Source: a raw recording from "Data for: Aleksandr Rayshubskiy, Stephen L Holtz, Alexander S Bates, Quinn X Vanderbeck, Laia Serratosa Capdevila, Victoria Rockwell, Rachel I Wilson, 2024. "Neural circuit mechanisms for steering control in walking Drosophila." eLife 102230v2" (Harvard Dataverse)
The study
The authors investigate neural circuits that control steering in walking Drosophila. This deposit holds 177 two-photon trials of the central complex from four experimental and four control flies.

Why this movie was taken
It is one trial (experimental fly 17, trial 29) of a collection made, by inference, to puff a substance (presumably ATP) onto P-EN1 neurons carrying the ATP-gated channel P2X2 while imaging E-PG compass neurons with GCaMP6f; controls lack the P-EN1 driver. It was not chosen for what it shows. Top: green is channel 1 (inferred GCaMP6f), magenta the red detector (source unknown). Bottom: green dF/F of the same field, black-red-yellow-white for 0 to 2.2, relative to each pixel's 20th percentile. 250 frames, 0.2421 s each, cover 0 to 60.5 s. Inferred puffs: 13.6, 30.8, 47.8 s; substance, dose and site unrecorded. Each frame averages 3 volumes of 16 planes (nominal step 4 µm), so depths overlap. Spatially smoothed, no motion correction: brain movement can also change dF/F. Neuropil unnamed (possibly the ellipsoid body seen obliquely); scale and orientation unknown; walking not shown.

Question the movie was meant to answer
Does the green signal change in strength or position during the trial, and is any change related in time to the inferred puffs?

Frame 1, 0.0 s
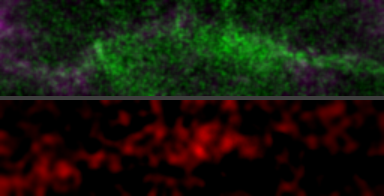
E-PG neurons form the fly's compass. Other work shows that their dendrites tile the ellipsoid body, where recurrent excitation and broad inhibition confine activity to one "bump" that tracks heading. E-PG axons reach the protocerebral bridge, where they contact P-EN1 neurons; these combine heading with turning velocity and project back to the ellipsoid body with an offset, pushing the bump around as the fly turns. Here P-EN1 cells presumably carry P2X2, a cation channel opened by ATP that fly neurons otherwise lack, so a local puff should depolarise them and could relocate the E-PG bump without a real turn. GCaMP6f in the E-PG cells reports the calcium that follows their firing.

No inferred puff has come yet, so this is spontaneous activity. GCaMP6f outlines an arched neuropil, possibly the ellipsoid body seen obliquely, with a thin process leaving one flank, probably a neurite bundle. The arch is brightest between its crest and that flank, but resting brightness also depends on expression and overlapping depths. Relative to each pixel's own baseline, calcium is only modestly raised, most clearly near the middle of the arch, with weaker scattered patches elsewhere close to noise. That suggests a weak bump at most; one frame cannot establish its position or stability.

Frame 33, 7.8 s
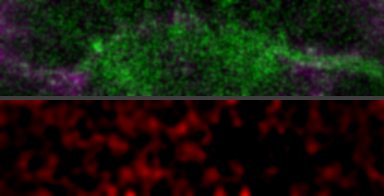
The E-PG neurons are active on their own, in brief bouts: no puff is due until 13.6 s. The modest rise near the middle of the arch became a clear bump between 0.7 and 1.0 s, centred just on the process side of the crest and reaching about 1.2 dF/F, and it was gone by 1.7 s. Calcium then stayed near noise until about 5 s. A weaker patch appeared at the shoulder beside the process at 5.3 s, spreading into that limb, then moved toward the crest by 6.6 s and was gone by 7.8 s, leaving that limb quiet.

In other work the bump shifts as the fly turns, and its amplitude rises with turning speed (PMC5440168). The one-second burst and the later crestward drift could reflect such movements, but walking is not shown. A bump moving into a poorly resolved part of the neuropil could also seem to fade. Landmarks hold still, so tissue movement is an unlikely cause. Spontaneous bursts of this size are the baseline against which any puff response must be judged.

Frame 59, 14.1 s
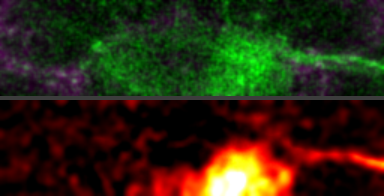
E-PG neurons in the limb beside the process have abruptly become strongly active, about half a second after the first inferred puff, with the first rise at 13.8 s. Until 13.6 s only weak, brief patches flickered near the crest, most clearly at 9.2 and 12.4 s, while this limb stayed quiet. By 14.1 s its calcium forms a compact, intense zone, exceeding the 2.2 dF/F scale at its core, and one thin strand of the neurite process also brightens, so connected neurites are probably active too.

The timing fits ATP depolarising P-EN1 cells, which then excite E-PG dendrites in the sectors they target; in isolated brains, activating P-EN neurons does raise calcium in E-PG cells (PMC5440168). The crest has dropped to its floor, as broad inhibition would predict, but it was already weak, so the suppression is small. Because the preceding bump was faint, this looks more like a new bump igniting than an old one sliding across.

Red-channel landmarks stay in place, so sideways tissue movement does not explain the rise. A coincidental turn or a nonspecific puff effect remains possible; repeat puffs and controls would test that.

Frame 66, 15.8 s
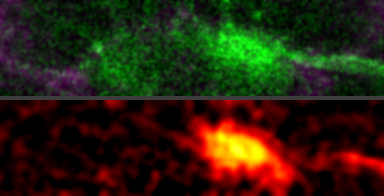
The E-PG activity ignited in this limb grew for another half second, and its centre then moved toward the crest while weakening. Calcium peaked at about 14.3–14.6 s, saturating much of the limb and strengthening in one strand of the neurite process. By 15.3 s the part of the limb farthest from the crest was fading, and by 15.8 s a compact, weaker patch occupied the shoulder between crest and process. Its crest-side edge rose from near baseline, so uneven decay alone does not explain the shift.

A single bump that moves while the opposite limb stays near baseline fits ring-attractor dynamics: P-EN1 input probably forced activity into one sector, then offset P-EN1 feedback or a real turn moved it on as the drive waned. GCaMP6f decay probably slows the apparent fading, but the gain toward the crest suggests continued firing. The bright strand of the process dimmed as the deep limb did, leaving a fainter strand beside it; landmarks stayed in place, so this looks like a change in which neurites are active, not tissue movement.

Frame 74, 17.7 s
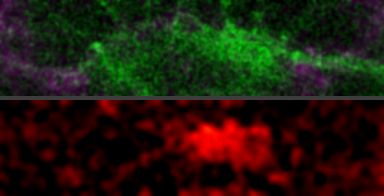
The E-PG neurons are losing the strong activity set off around the puff, after it crept farther toward the crest. The patch kept moving crestward until about 17.0 s, as its trailing side in the limb faded, and then largely stalled. Its core dropped steeply between 16.0 and 16.8 s, rallied briefly at 17.0 s, when the crest also gained, and is now weak and diffuse on the crest side of the shoulder. The neurite process also fell close to baseline.

P-EN1 excitation is probably waning as ATP diffuses away or is hydrolysed, which would remove both the drive and any offset push. The decline spans nearly two seconds, longer than GCaMP6f usually takes to clear a single brief transient, and the rally requires renewed firing, perhaps sustained by recurrent excitation. Slower walking could also weaken the bump. The opposite limb still shows no rival patch, consistent with a single relocated bump, though its persistence is not yet established.

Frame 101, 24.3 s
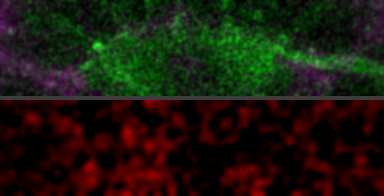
The E-PG neurons are now firing intermittently around the shoulder, with no puff inferred after 13.6 s. The puff-related activity had gone by 19.0 s, a weaker patch spread from shoulder into limb around 19.9–20.4 s, and calcium was near baseline from 20.9 to 22.1 s. A compact bump then ignited on the limb side of the shoulder at 22.4 s, peaked near 1.3 dF/F at 22.8 s and slid toward the crest by 23.3–23.6 s. It was gone by 24.1 s, leaving only near-noise patches. It stayed well below the puff peak and was about as strong as the spontaneous burst at 1.0 s.

The crest side gained as the limb side lost, so the bump moved, as it did after the puff but over a shorter path. The fast final loss suggests that firing stopped abruptly, leaving GCaMP6f to decay. Walking bouts could gate the bump's strength and a turn could move it, while a similar heading or lasting network bias brings it back near the same place. Residual P-EN1 drive could also contribute. Landmarks barely moved, so brain motion is an unlikely cause.

These recurrences show that shoulder activity and crestward movement do not require a fresh puff, weakening my earlier reading of the decline as simple ATP washout.

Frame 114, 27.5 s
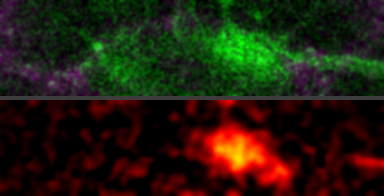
The E-PG neurons have abruptly reignited a strong bump at the shoulder, more than three seconds before the next inferred puff. From 25.3 to 26.5 s the shoulder sat at its calcium floor while only faint, scattered signal remained in the opposite limb. A weak, diffuse rise in the shoulder and its limb at 27.0 s became, within half a second, a compact zone reaching about 1.5 dF/F and tailing into the limb toward the process.

Such speed suggests synchronous firing amplified by recurrent excitation, perhaps as walking resumed or the fly turned; neither is visible. Landmarks hold still, so movement cannot explain the bump, and the streak along the process is probably activity in its neurites.

The circuit can therefore ignite here almost as abruptly as at 14.1 s, though less intensely, without an inferred puff. That makes coincidence a more serious alternative for the first response than I allowed, unless lingering P-EN1 drive or network bias favours this sector.

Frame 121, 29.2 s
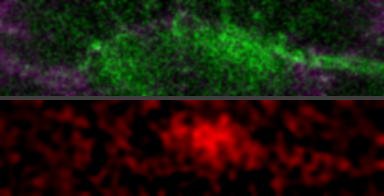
The E-PG neurons have lost the burst but kept a weaker bump, which has edged from the shoulder toward the crest. Calcium fell by about two-fifths within a quarter second of 27.5 s, and the tail in the limb faded over the next frames, leaving a diffuse patch by 28.2 s. It briefly rallied as a compact focus on the crest side at 28.7 s, then spread toward the crest and now sits at a modest level.

The first drop is fast enough to suggest that firing fell sharply, leaving GCaMP6f to decay, but the rally shows renewed firing. Recurrent excitation probably sustains the bump, while a small turn conveyed by natural P-EN1 activity could have moved it. Landmarks held their place, so the drift is unlikely to be tissue movement.

This modest drift resembles the one after the first puff but occurs with no new puff, so that drift need not reflect ATP-driven P-EN1 input. It also places a bump near the crest-side shoulder shortly before the 30.8 s puff.

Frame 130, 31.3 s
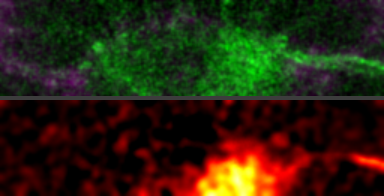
The E-PG neurons in the limb beside the process have ignited again, just after the second inferred puff at 30.8 s. Their preceding bump drifted to the crest and faded, leaving both crest and shoulder near baseline by 30.6 s. By 31.1 s calcium was rising low in the limb, and a quarter second later it nears the top of the 2.2 dF/F scale, while the crest stays at its floor.

With the shoulder quiet beforehand, this again looks like a new bump forming rather than the old one sliding over. P-EN1 cells opened by ATP probably excite these E-PG dendrites, with recurrent excitation amplifying the response and inhibition silencing other sectors.

The repeat in timing, limb and strength makes coincidence less likely than I argued at 27.5 s, when the spontaneous burst was weaker and nearer the shoulder. A turn provoked by the puff, or a nonspecific effect, remains possible. The same thin strand of the process has brightened as at 14.1 s, while red landmarks kept their position, so the same group of neurites is probably active again and sideways movement is not the cause.

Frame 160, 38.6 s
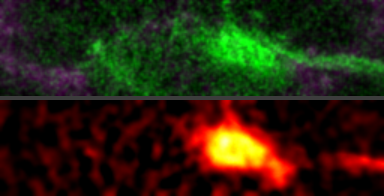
The E-PG neurons have moved their activity from the limb back to the shoulder, in a burst that approaches but does not match the puff responses. The puff-related activity in the limb stayed intense through 32.6 s, then held at a moderate plateau, still deep in the limb, until 34.0 s. It gave way to a compact shoulder bump by 34.5 s, which faded to a weak patch by 36.2 s. That patch settled lower in the limb from about 36.9 to 37.9 s, then the shoulder ignited, peaking near 38.4 s with calcium also up in the process.

This burst comes nearly eight seconds after the puff, so direct ATP drive is an unlikely cause; recurrent excitation during walking or turning is a better guess. Its core stays just under the 2.2 dF/F ceiling that both puff responses exceeded, and their total calcium rise was about 1.3 to 1.6 times larger. Position separates them too: intense activity deep in the limb has appeared only after puffs, then given way to the shoulder, although a weak patch could sit there without a puff. P-EN1 input may thus displace the bump temporarily before heading cues or network bias restore it. Landmarks did not move, so tissue movement cannot explain the return.

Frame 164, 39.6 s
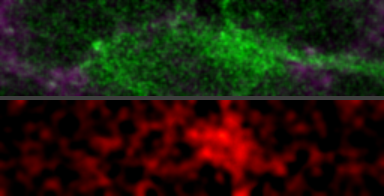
The E-PG neurons have let this spontaneous burst collapse within a second, as it slid a little way toward the crest. Shoulder calcium fell from near the 2.2 dF/F ceiling to roughly 1.4 in the first quarter second, declined more slowly through 39.4 s, then halved again to the weak, ragged patch now present. The limb-side tail and the neurite process faded early, while the crest side held its level and the crest itself gained modestly until 39.1 s. Uneven decay alone would not raise the crest, so the bump probably moved slightly, over a much shorter distance than after the first puff.

The stepped fall suggests that firing dropped, was briefly sustained, probably by recurrent excitation, and then failed; GCaMP6f clearance alone should be smoother. A pause in walking could withdraw the drive, and a small turn could shift the bump, though walking is not shown. Landmarks barely moved, so brain motion cannot explain the loss.

This burst ended faster than either puff response, which fits a brief internal drive better than lingering ATP.

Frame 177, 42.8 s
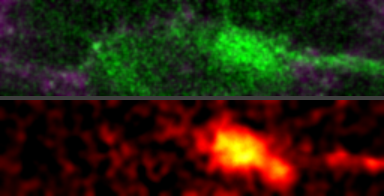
The E-PG neurons have fallen silent and then reignited the shoulder bump, about five seconds before the next inferred puff. The last remnant was near noise by 40.6 s; calcium began to climb at 41.8 s and built over about a second, at the shoulder and at a small separate focus near the base of the process. By 42.8 s the shoulder approaches 2 dF/F, and the two zones join. Neighbouring E-PG sectors are probably recruiting each other through recurrent excitation, though the small focus could be neurites at another depth. The opposite limb gains no rival bump.

This sector has now reignited near 23.3, 27.5, 35.0, 38.6 and 42.8 s, at intervals near four seconds where no puff intervenes; the 31.3 s response fits that spacing. That weakens my timing argument for the second puff, leaving its deeper limb position and greater strength as the better evidence. Rhythmic walking bouts or turns could pace the bursts, but neither is shown.

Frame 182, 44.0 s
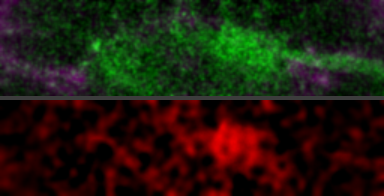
The E-PG neurons are ending this burst, again with a small slide toward the crest as it fades. Shoulder calcium held near its peak for about a quarter second, then fell steadily from 43.2 s onward to the weak, diffuse patch now present. The limb side faded first, while the crest side of the shoulder rose briefly at 43.2–43.5 s, leaving the remnant nearer the crest. That gain argues for a slight movement of the bump on top of uneven decay.

The smoother decline, compared with the stepped collapse at 39.6 s, probably reflects recurrent firing tapering off while GCaMP6f clears. Reduced walking drive could cause that, and a small turn could shift the bump, but walking is not shown. The small focus near the process base separated again by 43.2 s and was gone by 43.5 s, favouring a distinct sector or neurites at another depth. The process signal also faded, while landmarks shifted little.

With no puff involved, this limb-first fading shows that a crestward retreat is not specific to puff responses.

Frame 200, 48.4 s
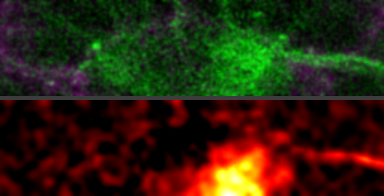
The E-PG neurons deep in the limb beside the process have ignited a third time, about half a second after the 47.8 s puff. The previous burst had gone by 44.7 s, and only weak patches appeared through 47.6 s. Calcium now approaches 2.2 dF/F, centred farther from the crest than the spontaneous shoulder bursts and cut off by the field edge, so its true peak may lie outside.

All three puffs have now been followed within about half a second by intense activity in this deep limb. The roughly four-second rhythm would have predicted a burst near 46–47 s, and none came, so I discounted the timing too far at 42.8 s. P-EN1 excitation of selected E-PG dendrites is the likeliest cause, although a puff-evoked turn remains possible. Faint signal near the crest has dropped to its floor, as after the earlier puffs, consistent with broad inhibition.

The same thin strand of the process has brightened as after the earlier puffs. Red landmarks stay in place through each puff, so this probably marks one recurring set of active neurites; pressure nudging the tissue sideways is not seen.

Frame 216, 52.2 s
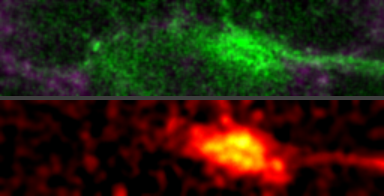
The E-PG neurons have returned their activity from the deep limb to the shoulder, then let it fade and rekindled it there. Calcium in the deep limb peaked near 48.8 s. By 49.6 s its outer edge had lost most of its signal, while sectors nearer the shoulder rose close to the top of the scale. Gain on one side and loss on the other fits a moving bump, as after the first puff: P-EN1 drive probably wanes and heading input or network bias pulls activity back.

The shoulder bump then weakened until about 50.5 s without dying out, recovered by 51.3 s together with the small focus near the process base, dipped again, and by 52.2 s has rebuilt to roughly 1.6 dF/F and spread crestward. The focus was brightest at 51.5 s, just after the shoulder's first recovery, so it did not lead the rebound. This rekindling, over three seconds after the puff, resembles spontaneous bursts, so it probably reflects recurrent excitation rather than ATP.

The strand that brightened after the puff dimmed as the bump moved, while landmarks kept their position, so a sideways tissue shift does not account for the deep-limb displacement.

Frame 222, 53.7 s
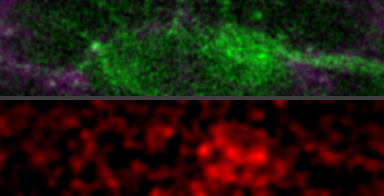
The E-PG neurons have let the shoulder bump fail in two steps, with a brief re-firing between them and no move to another sector. Calcium fell from about 1.6 dF/F to a diffuse 0.7 by 52.7 s, rebounded to just above 1 within a quarter second, held through 53.2 s, then halved to the ragged, weak patch that remains.

The rebound requires renewed firing, because GCaMP6f decay alone cannot raise calcium. Recurrent excitation probably rescued the bump once before its drive, perhaps tied to walking, dropped too low. The stepped loss resembles that at 39.6 s, suggesting that bursts here contain short pulses of firing. A brief depth shift could mimic part of the dip, but landmarks stayed nearly in place.

The small focus near the process base revived together with the shoulder and faded with it, as if both share a drive here. The opposite limb still gains no clear bump. Coming over four seconds after the puff, this flicker is probably internal rather than ATP-driven.

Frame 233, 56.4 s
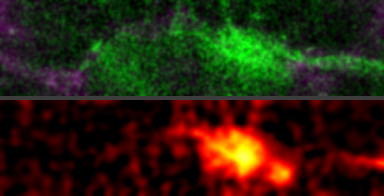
The E-PG neurons have fired two more shoulder bursts, the second more than eight seconds after the last puff. Calcium was weak at 54.2 s, reached about 1.4 dF/F by 54.7 s, then faded to a diffuse patch by 55.9 s. Half a second later it is near 2 dF/F. The first burst's crest-side edge gained at 54.9 s while its limb side weakened, so the bump probably moved slightly crestward before fading; the second is centred back toward the limb. A small turn relayed by natural P-EN1 activity could shift it this way, and recurrent excitation could amplify both bursts, but walking is not shown.

The small focus near the process base rose only moderately as the first burst began and dropped out by 54.9 s while the shoulder stayed active, then became strong with the second. Its activity thus fits a limb-side edge that is left behind when the bump moves crestward. Bursts now recur about every two seconds, so the four-second rhythm I used at 48.4 s to judge puff timing was unreliable. Landmarks held their place throughout.

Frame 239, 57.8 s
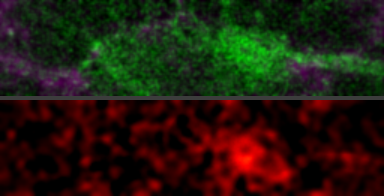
The E-PG neurons strengthened this shoulder burst for another half second and then let it die in place, nine to ten seconds after the last puff. Calcium reached roughly 2.1 dF/F at 56.9 s, dropped sharply within a quarter second and then declined more gradually to the diffuse patch of about 0.7 now present. Firing probably fell abruptly and then tapered while GCaMP6f cleared; recurrent excitation could have built the peak until a drive perhaps tied to walking weakened.

The crest-side extension faded early, while the small focus near the process base stayed bright through 57.3 s as the shoulder weakened. That reverses the limb-first order seen at 39.6 and 44.0 s, so a crestward retreat is not a fixed feature of burst endings. It also supports the focus being a partly independent sector or neurites at another depth.

No other sector clearly took over, and landmarks moved too little to explain the loss.

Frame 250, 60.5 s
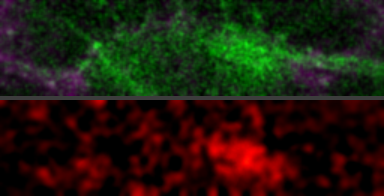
The E-PG neurons have fallen quiet once more and are starting to rekindle the shoulder bump as the trial ends, nearly 13 seconds after the last puff. The remnant was near noise by 58.8 s and indistinguishable from its surroundings at 59.3–59.5 s. A weak, diffuse rise at 60.0 s has since become a patch of roughly 0.7 dF/F centred on the shoulder. Recurrent excitation is probably amplifying a returning drive, perhaps linked to walking, at a sector favoured by heading or network bias. Whether it would have become a full burst is unknown.

Across the trial, strong shoulder bursts needed no puff, whereas intense deep-limb activity followed all three puffs within about half a second and then returned to the shoulder. That pattern supports P-EN1 input temporarily displacing the bump. Puff-evoked turns remain possible without walking data; tissue movement is less likely, because landmarks stayed in place around each puff.

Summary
E-PG compass neurons concentrate their activity into one bump through recurrent excitation and broad inhibition; P-EN1 neurons normally push that bump around as the fly turns. Here, GCaMP6f reported one spontaneous burst beside the crest at 0.7–1.0 s (about 1.2 dF/F), then only weak patches until the first inferred puff (13.6 s). Within about half a second of it, E-PG neurites deep in the limb beside the process ignited. Activity then shifted to the shoulder by 15.8 s and faded by 19.0 s. Similar deep-limb activity followed the puffs at 30.8 and 47.8 s, and each time activity later returned to the shoulder.

Between puffs, the shoulder fired repeatedly without one: near 23.3, 27.5, 38.6 and 42.8 s, then several times from 51.3 s to a weak rise at 60.5 s. Several of these bursts, like the puff responses, slid toward the crest before fading. The opposite limb never formed a strong rival bump. P-EN1 excitation probably displaced the bump temporarily, while recurrent excitation and perhaps walking drove the shoulder bursts.

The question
The E-PG signal clearly changes in strength and position, and both are related to the puffs in part. Intense deep-limb activity appeared within about half a second of all three (14.1, 31.3 and 48.4 s), then gave way to the shoulder (15.8, 34.5 and about 49.6 s). These were also the strongest events: they alone exceeded the display ceiling, and their total calcium rise was about 1.25 to 1.6 times that of the largest spontaneous burst, although shoulder bursts came close. Deep position with puff timing is the best evidence. Red-channel landmarks did not shift sideways at any puff, which argues against tissue movement; a depth change is harder to exclude.

Other trials in this archive point the same way. In one control fly without the P-EN1 driver, nine puffs gave no consistent time-locked rise, although a strong spontaneous bump arose from about 33 s. In one trial from each of two other experimental flies, puffs tended to raise activity at one position per fly. In isolated brains, P-EN activation excites E-PG cells (PMC5440168). Three puffs in this trial, inferred puff times and contents, a field that cuts off the deep limb, a single control trial and missing walking data still leave P-EN1 causation unproven.

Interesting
1. One E-PG burst before the first puff reached about 1.2 dF/F beside the crest, but afterwards the shoulder fired more often and up to about 1.8. P-EN1 activation could leave lasting excitability or a sector bias, or the fly may simply have begun walking; the control trial also changed from quiet to strongly active, so P-EN1 drive is not required for such a change. Confidence in the change is moderate, in its cause low. Longer pre-puff recordings with walking tracked would test this.

2. The bump returned to the same shoulder after each displacement. A stable heading cue or network bias could anchor it. Confidence is moderate, because depths overlap and the field is cropped. Rotating a visual cue should move the return site if heading anchors it; a fixed site would favour bias.

3. Different strands of the neurite process lit up with different bump positions: one after every puff with the deep limb, another beside it with shoulder bursts. They are probably neurites of E-PG cells from different sectors. Confidence is moderate, because the strands overlap and depths are summed. Plane-resolved imaging with sparse E-PG labelling could trace each strand to its sector.

